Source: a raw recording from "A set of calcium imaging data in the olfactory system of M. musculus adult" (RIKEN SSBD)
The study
In vivo two-photon GCaMP imaging of the adult mouse olfactory system (sensory neurons, their axon terminals in olfactory bulb glomeruli, and mitral/tufted cells), made to compare activity during nasal airflow and during odors at several dilutions.

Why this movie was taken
It is one full-field odor recording of many. A living, tracheotomized mouse receives fenchone (1:100, from the file name) under artificial sniffing, inferred as one cycle per 0.6 s. GCaMP3 reports calcium in mitral/tufted cells (dendrites in glomeruli, inferred). Both panels show the same 509 x 509 µm field. Left: fluorescence in gray. Right: dF/F against the mean of 48-53 s; black no change, red +30%, yellow +80%, white +150% or more, blue -25%, cyan -50%. 88 frames, 0.429 s apart, 3-frame running mean, cover 39.9-77.3 s of an 81 s recording. Odor times are not recorded; onset near 55 s is inferred from signal timing in sampled trials of the series, and the offset is unknown. The right panel is blurred (4 µm). No motion or bleaching correction; single sniffs are not resolved, and fast flicker or banding may be aliasing.

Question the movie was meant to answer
Does mitral/tufted calcium signal change around the fenchone presentation, and if so where, when and in which direction?

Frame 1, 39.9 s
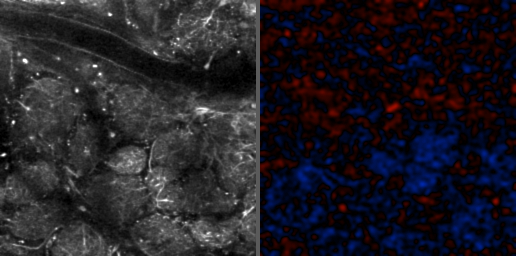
Mitral and tufted cells, the output neurons of the olfactory bulb, each send an apical dendrite into a glomerulus, where it branches into a tuft. There, axons of sensory neurons that share one odorant receptor release glutamate onto the tufts, while periglomerular and short-axon cells shape the response, partly by inhibition. GCaMP3 brightens when calcium enters the dendrites during activity, so each glomerulus reports one receptor channel's output, and a fall could mean inhibition or loss of ongoing drive. In this tracheotomized mouse, artificial sniffs pull air through the nose independently of breathing, and airflow alone can excite some sensory neurons in other work. Fenchone will test which channels rise or fall above that background.

For now the bulb is probably in its pre-odor state. Dendritic tufts fill rounded glomeruli, most roughly 60-110 µm across, separated by darker tissue, and a large vessel, unlabelled, crosses above them. No glomerulus is strongly active. Several neighbouring glomeruli below the vessel sit modestly under their 48-53 s level as coherent patches, so their calcium is probably still fluctuating with spontaneous or airflow-driven input, though slow drift in focus could contribute. Weak, speckled increases elsewhere, including over the vessel, are mostly noise.

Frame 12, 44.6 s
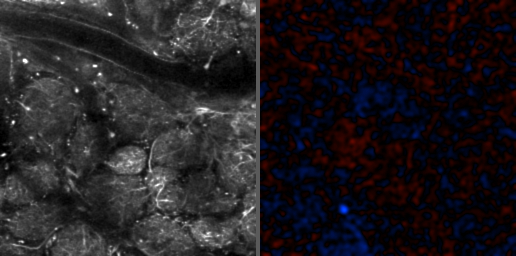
The glomeruli are still idling, with calcium in the mitral/tufted tufts wavering by a few percent around baseline and no channel holding a response. The group below the vessel that began under baseline recovered within about a second, dipped again more weakly, rose slightly near 43.8 s and is now close to neutral. The compact bright glomerulus, its right neighbour and the small one beneath them rise and fall almost together, cresting near 40.8, 42.0 and 43.8 s, while a glomerulus to the left dips by about 8% around 42.5-42.9 s and then recovers. Such quick reversals make the slow focus drift I suggested earlier less likely for these patches.

The spacing of those crests is close to the 1.5 s beat expected if 0.6 s sniffs are sampled every 0.43 s. Airflow-driven receptor input is therefore the likeliest source of the shared waver, in only some channels; the solitary leftward dip may be spontaneous.

One tiny punctum between glomeruli went from above to below baseline and stayed low. It may be a single process quieting, or one shifting slightly out of focus, so it is not evidence of inhibition.

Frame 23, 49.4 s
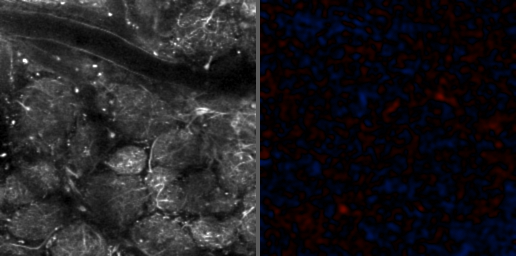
The bulb still shows no sustained odor-like response; the same glomeruli keep wavering together by a few percent. The compact bright glomerulus and its right neighbour crest near 45.1, 46.8, 48.1-48.5 and 49.8 s, close to every 1.5 s. That regularity fits sniff-locked, airflow-driven input seen as a slow beat better than independent local events. The large glomerulus hardly follows the beat; its upper part rises separately by about 6% around 45.5 s and is back by 47.6 s, so coupling to airflow differs between channels.

Two small neighbouring glomeruli near the left edge dip from about 45.1-45.5 s, most clearly near 45.9 s, and are back by 48.1-48.5 s. This slower excursion probably reflects local receptor drive or inhibition.

The isolated punctum stays low through 46.8 s, weakens at 47.6 s and is slightly above baseline at 49.4 s. Its reversal argues against lasting loss of signal, but cannot separate a quiet period in one process from a small focus shift.

The near-neutral state after 48 s is partly built in, because these frames belong to the reference period, so it does not prove that the glomeruli became quieter.

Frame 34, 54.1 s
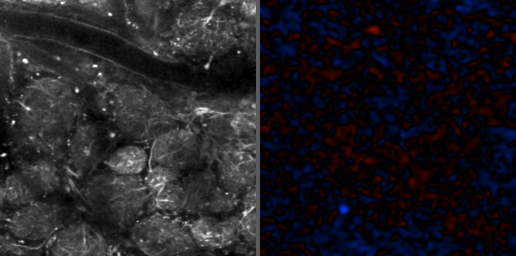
The mitral/tufted tufts are still fluctuating around baseline, and no glomerulus has started a sustained response by 54.1 s. The upper part of the large glomerulus below the compact bright one rises by a few percent at 50.2 s and fades over the next second. The compact bright glomerulus dips as a whole, by about 5%, at 51.9-52.4 s and recovers by 52.8 s; its right neighbour dips more weakly at the same time. The dip is somewhat deeper than earlier troughs of their shared waver but falls in step with it, so a weaker phase of airflow-driven input is likelier than inhibition aimed at one glomerulus. Faint brightening along the vessel wall at 52.4 s leaves room for a small tissue shift as well.

The isolated punctum swings again, above baseline through 50.2 s, then low from 51.9 s onward. Its repeated reversals, several seconds long and out of step with the glomeruli, look more like one process moving through focus or flickering on its own than network inhibition. These fluctuations are the background any fenchone response must exceed.

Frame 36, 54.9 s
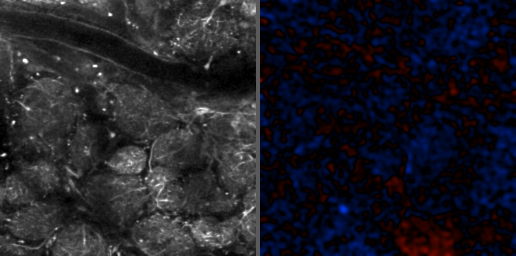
One glomerulus has begun a coherent calcium rise, the first candidate fenchone response. At the lower edge of the field, the glomerulus left of the bright, mesh-like one shows nothing at 54.5 s. By 54.9 s its tufts average only about 5% above baseline, but the rise fills the glomerulus and stops near its border. The timing fits the inferred odor onset, so receptor axons there are probably starting to release glutamate onto mitral/tufted dendrites. One frame cannot yet separate this from a larger spontaneous event, and the running mean blurs its exact start and dilutes its size.

The glomerulus right of the compact bright one turns about 5% below baseline, as does the one above the vessel, while the one at the right edge was already low at 54.1 s. Early lateral inhibition is possible, but these dips are hardly larger than the earlier fluctuations. A curved dendrite beside the first has paired bright and dark flanks, suggesting a slight tissue shift, which would not readily explain a rise filling a whole glomerulus.

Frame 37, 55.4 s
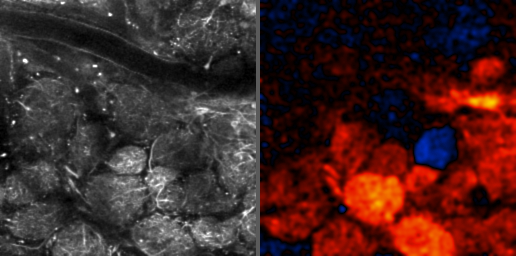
The bulb is now responding to what is very probably fenchone, with excitation in many glomeruli and suppression in at least one. Within one frame, calcium rises to roughly 40-45% above baseline in the large glomerulus below the compact bright one and in the early responder at the lower edge, and to about 50-70% in fibres below the vessel. Receptor axons are probably releasing glutamate strongly onto these tufts. The compact bright glomerulus and the mesh-like one gain only about 16%, and part of the diffuse rise between glomeruli may be out-of-focus dendrites.

The glomerulus right of the compact one instead falls about 13% throughout, ending sharply against rising neighbours and visibly dimming in raw fluorescence. Tissue movement would hardly produce that boundary. Its tufts must have had ongoing calcium to lose. Periglomerular or short-axon cell inhibition is possible, but in other work suppressed mitral/tufted calcium usually comes with reduced glutamate release onto the same glomerulus (PMC8059884), so lost receptor drive is at least as plausible. Its weak dip at 54.9 s now looks like the start of this suppression, whereas the right-edge dip has reversed into a rise.

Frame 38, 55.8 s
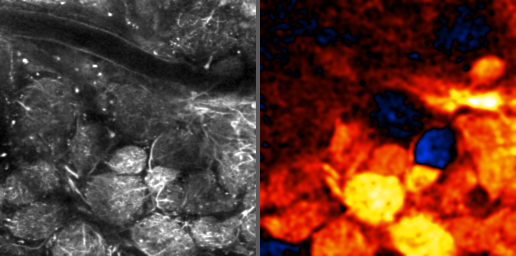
Fenchone-driven excitation is still building, while suppression holds steady for the moment. Calcium in the large glomerulus and the early responder climbs to roughly 85-90% above baseline, and the fibres below the vessel exceed 100%, reaching about 150% in places. The small glomerulus directly under the suppressed one rises to about 70%, but the compact bright one and the mesh-like one only to about 40%. These graded gains suggest that receptor channels differ in drive, although a bright baseline also limits fractional change. GCaMP accumulation over successive sniffs and the running mean probably slow the apparent rise.

The suppressed glomerulus stays about 13% down, even beside strongly excited tufts. Its inhibition or loss of drive may be steady; diffuse light from active dendrites could also hide a deeper fall. The glomerulus between it and the vessel now shows a weak, patchy decrease of about 4% as neighbouring tissue rises, making a second suppressed channel possible. One small glomerulus toward the lower right rises only about 10%, so excitation is widespread but still channel-specific.

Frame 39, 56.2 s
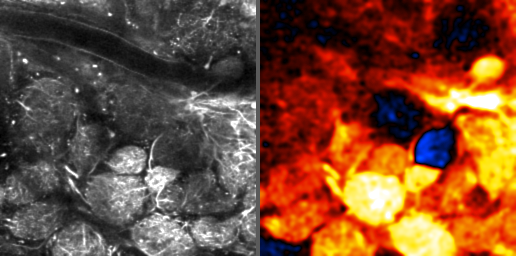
Fenchone-driven excitation is still growing in strength and reach. Calcium in the large glomerulus and the early responder passes 115% above baseline, and the fibres below the vessel now reach about 150% over a longer stretch. A sudden step smoothed by the three-frame mean should have finished by about now, so the climb is probably mostly real: repeated sniffs loading calcium into the tufts, plus GCaMP3's slow kinetics. A small round glomerulus beside the vessel reaches about 90% and now stands out in raw fluorescence. The mesh-like glomerulus, dimmer in its response, gains about 50%.

The big, dim glomerulus at the left, barely raised before, gains roughly 20%. Weakly driven tufts may be joining late, but a rise near 10% also covers the unlabelled vessel, so some of it is probably out-of-focus light.

The strongly suppressed glomerulus deepens slightly, to about 17% down. Its neighbour toward the vessel stays weakly, patchily low while tissue around it brightens, strengthening the case for a second suppressed channel.

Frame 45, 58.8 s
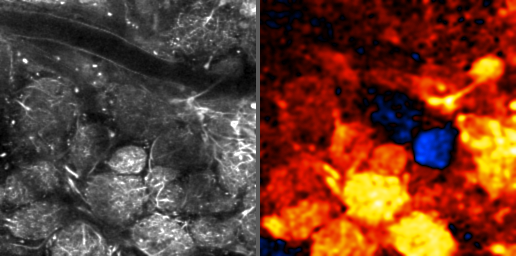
Fenchone-driven excitation now separates into brief and sustained channels. The small glomerulus under the suppressed one collapses from about 80% above baseline at 56.7 s to about 20% by 58.4 s, and the mesh-like one falls from about 40% to under 10% by 58.8 s. Fibres below the vessel follow, dropping steeply from about 57.5 s. The large glomerulus and the early responder sag to about 90% but stay strongly excited, and the fibre-rich one at the right edge also holds near 80%. Fenchone is therefore probably still present, with receptor adaptation or feedback inhibition ending some outputs early; odor offset with slower decay elsewhere is possible.

As the other fibres quiet, an active process, probably a dendrite, stands out joining the small round glomerulus beside the vessel to the branch point below.

The glomerulus above the vessel, slightly low at onset, crosses baseline and reaches about 10% above it, a slow recruitment beginning while others adapt.

The suppressed glomerulus deepens to about 19% down as surrounding glow fades, so stray light may have masked some of its fall. Its persistence after its lower neighbour quiets argues against that neighbour alone driving it. The second suppressed channel also persists.

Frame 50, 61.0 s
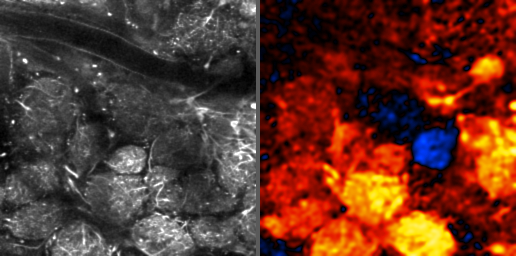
The strongly excited tufts are slowly losing calcium while fenchone drive probably continues. The large glomerulus slips from about 90% to about 70% above baseline, the fibre-rich one at the right edge fades patchily, and the dendrite joining the small round glomerulus to its branch point weakens too. The early responder barely declines, staying above 80%. GCaMP3 signals usually decay within about a second once firing stops, so a sag this shallow over 2 s makes the odor offset I considered at 58.8 s less likely, though firing can outlast an odor. Receptor adaptation or growing feedback inhibition probably acts to different degrees in each channel.

The small glomerulus under the suppressed one drifts close to baseline and the mesh-like one reaches it, confirming brief responses. The glomerulus above the vessel instead stays about 10% up.

The suppressed glomerulus is about 20% down as excitation around it wanes, so its inhibition or lost drive is sustained rather than tracking its neighbours' activity. The second suppressed glomerulus becomes slightly more continuous, still only about 4% below baseline; fading glow from active dendrites may be unmasking it.

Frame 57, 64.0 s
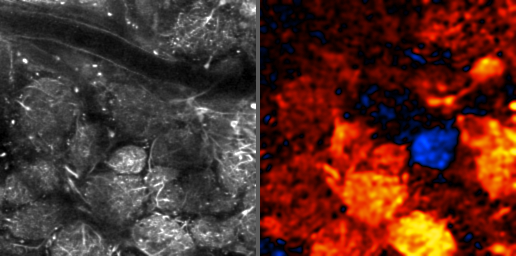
One channel bursts on its own while fenchone drive probably persists. The oval glomerulus in the lower left gives a late burst of calcium, climbing across its whole tuft from about 35% to 46% above baseline by 61.8 s, then falling to about 30% by 63.1 s and under 20% by 64.0 s. No other channel follows the same course, so tissue movement or a common odor offset is unlikely. Its mitral/tufted cells probably fired more, then less, as excitation and local inhibition shifted, although aliased sniffing could shape such a burst.

The large glomerulus sags to about 50%, whereas the early responder still holds near 75%; the glomerulus to the early responder's left falls from about 50% to 30%. This is consistent with channel-specific adaptation. The glomerulus above the vessel moves the other way, creeping up to about 15%, so one output is being recruited while most adapt.

The strongly suppressed glomerulus stays about 17% down. The second becomes patchier as surrounding glow fades, weakening my unmasking idea; its suppression may be waning.

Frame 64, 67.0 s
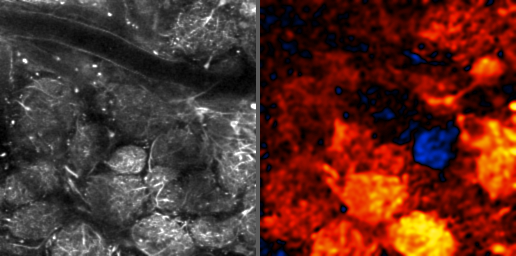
Fenchone-driven output has settled into a plateau in the strongest channels, while the oval glomerulus in the lower left fires again. Its calcium climbs from about 20% above baseline at 64.4 s to about 35% at 64.8-65.3 s, then eases toward 22% by 67.0 s, so its mitral/tufted cells weaken and restart, probably as excitation and local inhibition trade off. Its bursts peak about 3.5 s apart, longer than the 1.5 s beat expected if the inferred sniff rate is correct, so simple aliasing fits poorly. The glomerulus left of the early responder rises too, from about 30% to 40%, so the renewed drive is partly shared.

The large glomerulus stops sagging, staying near 50-55%, and the early responder holds at 70-78%. Persistent receptor drive is likely, although the odor offset remains unknown. The glomerulus above the vessel keeps climbing, to about 20%.

The strongly suppressed glomerulus eases from about 17% to 13% below baseline. The second is near baseline on average after 66 s, so its weak suppression is probably lifting while excitation elsewhere continues.

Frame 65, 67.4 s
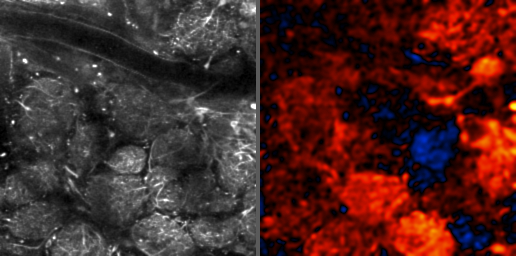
Fenchone-driven output is dropping in many channels at once, so odor offset is now the likeliest explanation, about 12 s after the inferred onset. In one frame, calcium falls from about 70% to under 40% above baseline in the early responder and from about 50% to under 30% in the large glomerulus, while the compact bright one sinks close to baseline. This shared, abrupt loss contrasts with the earlier staggered sags and probably means that receptor axons are releasing less glutamate, although a bulb-wide surge of inhibition could look similar.

The mesh-like glomerulus, excited only briefly at onset, falls patchily to about 5% below baseline, as does the small glomerulus just under the suppressed one. Inhibition may be outlasting excitation there. The small round glomerulus beside the vessel and its dendrite barely change, and the glomerulus above the vessel stays about 20% up, arguing against a uniform dimming.

The strongly suppressed glomerulus stays about 11% low but is less uniform. The second is near baseline on average, with scattered low patches.

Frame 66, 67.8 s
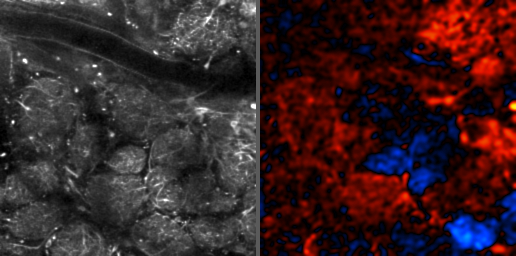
The bulb is reversing its odor response, which makes fenchone offset much more likely: excited glomeruli lose calcium while the strongly suppressed one regains it. Calcium in the early responder falls from about 37% above baseline to zero, and in the large glomerulus from about 28% to 14%, while the suppressed glomerulus returns from about 11% down to within 5% of baseline. Opposite changes in neighbours argue against the bulb-wide inhibition I considered and against general dimming.

Some tufts overshoot. The compact bright glomerulus, excited until now, drops about 12% below baseline, the small one under the suppressed glomerulus about 15%, and the mesh-like one about 25%. The last two had quieted several seconds before, and the large glomerulus, excited far more, has not undershot. Simple exhaustion by recent firing therefore explains little; lingering inhibition or reduced airflow-driven receptor input is likelier.

The small round glomerulus beside the vessel and its dendrite now fade too, so their stability at 67.4 s was only a lag.

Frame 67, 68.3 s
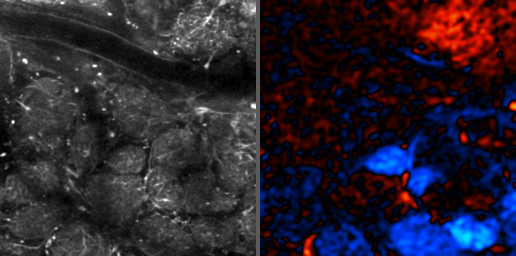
The bulb has passed from odor excitation into a post-odor depression, which probably dates fenchone's end to about 67 s. The early responder falls within one frame from baseline to about 23% below it. The compact bright glomerulus sinks to about 28%, visibly dimmer in raw fluorescence, and the mesh-like one to about 35%. The large glomerulus, the most strongly excited, only returns near baseline. Undershoot thus does not track earlier excitation. It is deepest instead in glomeruli that wavered at the sniff beat before the odor, whereas the large one scarcely did. That points to lost airflow-driven input, or to lingering inhibition that shows only in channels with resting calcium to lose.

The glomerulus suppressed throughout the odor is now almost neutral, while a process along its border with the compact one stays low. Inhibition or lost drive has therefore moved to other channels rather than growing everywhere.

The glomerulus above the vessel holds about 24% above baseline on average. It climbed throughout the odor and did not fall at its end, so its mitral/tufted cells are probably still firing.

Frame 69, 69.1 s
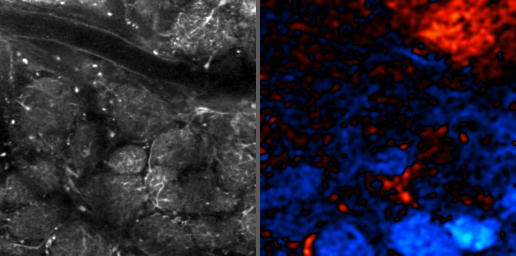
Post-odor depression is splitting by channel: some glomeruli are already recovering while others stay deeply depressed. The compact bright glomerulus holds nearly 30% below baseline at 68.7 s, then regains calcium to roughly 13% below by 69.1 s and brightens again in raw fluorescence. The small glomerulus under the formerly suppressed one recovers over both frames to near baseline. Their tufts are probably being released from brief inhibition or regaining airflow-driven input.

The early responder and its mesh-like right neighbour stay about 25-40% down, and the glomerulus to the early responder's left becomes more uniformly depressed, about 17%. Because neighbours recover at different rates, one bulb-wide loss of drive, shared equally, is unlikely to be the whole cause.

The glomerulus suppressed during fenchone now rises patchily just above baseline, a possible rebound, but no larger than pre-odor fluctuations.

The glomerulus above the vessel holds near 25% with no decay, which makes slow calcium clearance less likely than continued firing.

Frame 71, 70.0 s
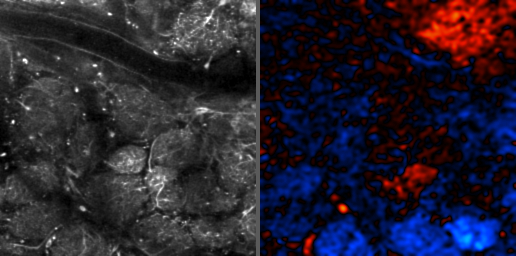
The bulb is coming out of its post-odor depression at different speeds, and one channel now overshoots. The small glomerulus under the formerly suppressed one, back near baseline at 69.1 s, gains calcium over the next two frames until it averages about 13% above baseline, with roughly 20% in its upper part. It responded only briefly to fenchone and dipped at odor offset, so its mitral/tufted cells may be rebounding as inhibition lifts, or airflow drive may be returning. Slight displacement could explain the spots on its border at 69.1 s, but less readily this broad patch.

The formerly suppressed glomerulus rises weakly and more evenly at 69.6 s, then becomes patchy again, so its rebound remains unconvincing. The compact bright glomerulus returns close to baseline, while the early responder and the mesh-like glomerulus regain only a little, to about 18% and 27% down. The glomerulus to the early responder's left stays depressed, about 16%.

The glomerulus above the vessel still holds near 25%, consistent with continued firing.

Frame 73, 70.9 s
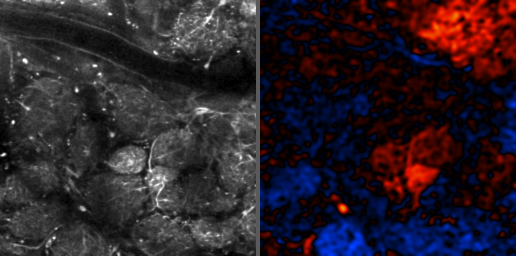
The bulb is moving from post-odor depression to a local rebound, strongest in a cluster of adjoining glomeruli. Calcium in the small glomerulus under the formerly suppressed one climbs to about 26% above baseline, and by 70.9 s the suppressed glomerulus itself is raised nearly throughout, by about 9%. That coherent rise makes its rebound more convincing than I allowed at 70.0 s, though a crest of the sniff-linked waver may add to it. The compact bright glomerulus, excited by fenchone, also rises by about 10%, so release from odor-evoked suppression cannot be the only cause; waning shared inhibition or returning airflow drive is probable. The process along the border between those two, low at 68.3 s, is now above baseline, as is one leaving the small glomerulus below, suggesting that the activity includes dendritic shafts.

The early responder and its mesh-like neighbour recover quickly, to roughly 10% below baseline, but the glomerulus to the early responder's left stays about 17% down. Release is therefore still channel-specific. The glomerulus above the vessel remains about 25% up.

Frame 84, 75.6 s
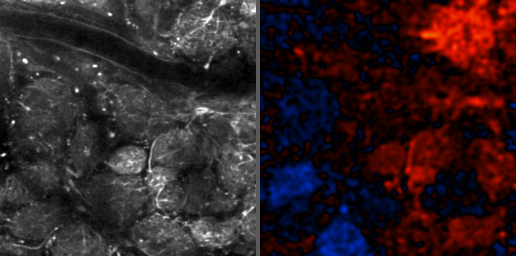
The post-odor rebound is easing and spreading. In the small glomerulus under the formerly suppressed one, calcium falls unevenly from about 26% to 16% above baseline. The mesh-like glomerulus, the most depressed after fenchone, crosses baseline by 72.6 s and reaches about 11% above it. The fibre-rich glomerulus at the right edge fills in too, and fibres below the vessel brighten last, from about 73.4 s.

Several of these channels waver together, stronger near 72.6, 73.9 and 75.6 s and weaker between. That spacing roughly matches the 1.5 s beat expected from aliased sniffs and the waver seen before the odor, so airflow-driven input is probably back in these channels.

The glomerulus left of the early responder, which reached about 19% below baseline near 72-73 s, and the one above the oval glomerulus, about 15% down then, are both still about 11% down, some 8 s after probable odor offset, while the large dim left glomerulus is weakly low. The oval glomerulus itself is only a few percent low. Such persistence suggests receptor adaptation or prolonged inhibition in selected channels. The glomerulus above the vessel remains active, near 28%.

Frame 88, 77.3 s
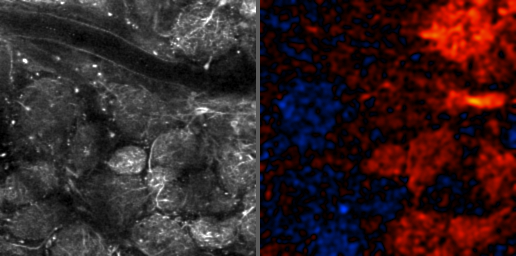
The last depressed channels are approaching baseline about 10 s after probable fenchone offset, while excitation persists elsewhere. The glomerulus left of the early responder and the one above the oval glomerulus are still about 11-14% below baseline at 76.4 s, then recover to about 5% down by 77.3 s. Both had been regaining calcium slowly for several seconds, so gradual release from inhibition or slow receptor recovery fits at least as well as an abrupt return of drive. The large dim left glomerulus stays weakly low.

The compact bright glomerulus, the formerly suppressed one, the early responder and its mesh-like neighbour dip together near 76.4 s and rise again by 77.3 s, continuing the shared waver that probably reflects airflow-driven input sampled too slowly. Fibres below the vessel instead climb steadily to about 40% on average, near 60% in places, without that dip, so a separate drive probably excites these processes. The glomerulus above the vessel remains near 28%. Fenchone's after-effects therefore probably keep the bulb off baseline as the recording shown here ends; two other fenchone trials of this field end in much the same state.

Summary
Receptor axons excite mitral/tufted dendrites in glomeruli, while local interneurons can suppress them; GCaMP3 reports the resulting calcium. From 39.9 to 54.5 s, several glomeruli wavered by a few percent, mostly together about every 1.5 s, as expected if airflow-driven sniff responses are sampled too slowly. The early responder at the lower edge rose about 5% at 54.9 s; by 55.4 s many glomeruli were excited and one was falling. Excitation peaked at 56-57 s, near 120% in the large glomerulus and the early responder. The small glomerulus under the suppressed one, the mesh-like one and fibres below the vessel largely quieted within about 2-3 s, while the large glomerulus and early responder stayed 50-80% up until 67.0 s. The oval one waxed and waned, and the glomerulus above the vessel climbed slowly. At 67.4-68.3 s excitation collapsed and the suppressed glomerulus recovered, probably because fenchone ended. Several glomeruli then fell about 15-40% below baseline and recovered at different times through 77.3 s, some with a modest rebound. Receptor drive, adaptation and inhibition probably combine differently in each channel.

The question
Yes: mitral/tufted calcium changes in both directions around the inferred presentation. Against the small fluctuations at 39.9 s, the frame at 55.4 s shows widespread excitation, strongest in the large glomerulus, the early responder and fibres below the vessel, with suppression sharply confined to one glomerulus. Both persist at 64.0 s. At 68.3 s the pattern has largely reversed, and at 77.3 s the bulb is still off baseline. Two other fenchone trials of the same field repeat the onset, the suppressed glomerulus, the collapse near 67 s and the undershoots at closely matching times, so these are locked to the trial and not spontaneous. Attribution to the odor itself remains partial: odor times are unrecorded, no air-only trial was examined, and single sniffs are unresolved. The second suppressed glomerulus falls only about 4% and remains uncertain.

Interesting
First, one glomerulus falls about 13% at onset and stays roughly 13-20% down for 12 s, even after its excited lower neighbour quiets, then rises about 10% above baseline. Its sniff-beat waver shrinks to less than half during the odor and returns afterward. I am confident of the suppression. Reduced glutamate drive fits, and in other work suppressed mitral/tufted calcium usually accompanies reduced glutamate release (PMC8059884), but lateral inhibition is not excluded. Imaging receptor terminals or glutamate together with the tufts, with local GABA-receptor block, would separate these.

Second, post-odor depression does not track earlier excitation: the mesh-like glomerulus, excited to only about 50% and briefly, falls furthest, while the large one, excited above 120%, only returns to baseline. Its depth instead follows how strongly each glomerulus wavered at the sniff beat before the odor, in all three trials. Airflow is a known source of resting glomerular activity (PMC13116878), so loss of airflow-driven input, or inhibition visible only where resting calcium exists, is likely. Trials with airflow stopped at odor offset would test this.

Third, the glomerulus above the vessel ramps up from about 56 s, reaches about 20% by 67.0 s and stays 24-29% up to 77.3 s. The rise starts about a second after odor onset and recurs in both other trials, so it is not an off-response; slow recruitment of excitatory drive or of disinhibition could cause it. Varying odor duration, with blank trials, would show what sustains it after the odor.

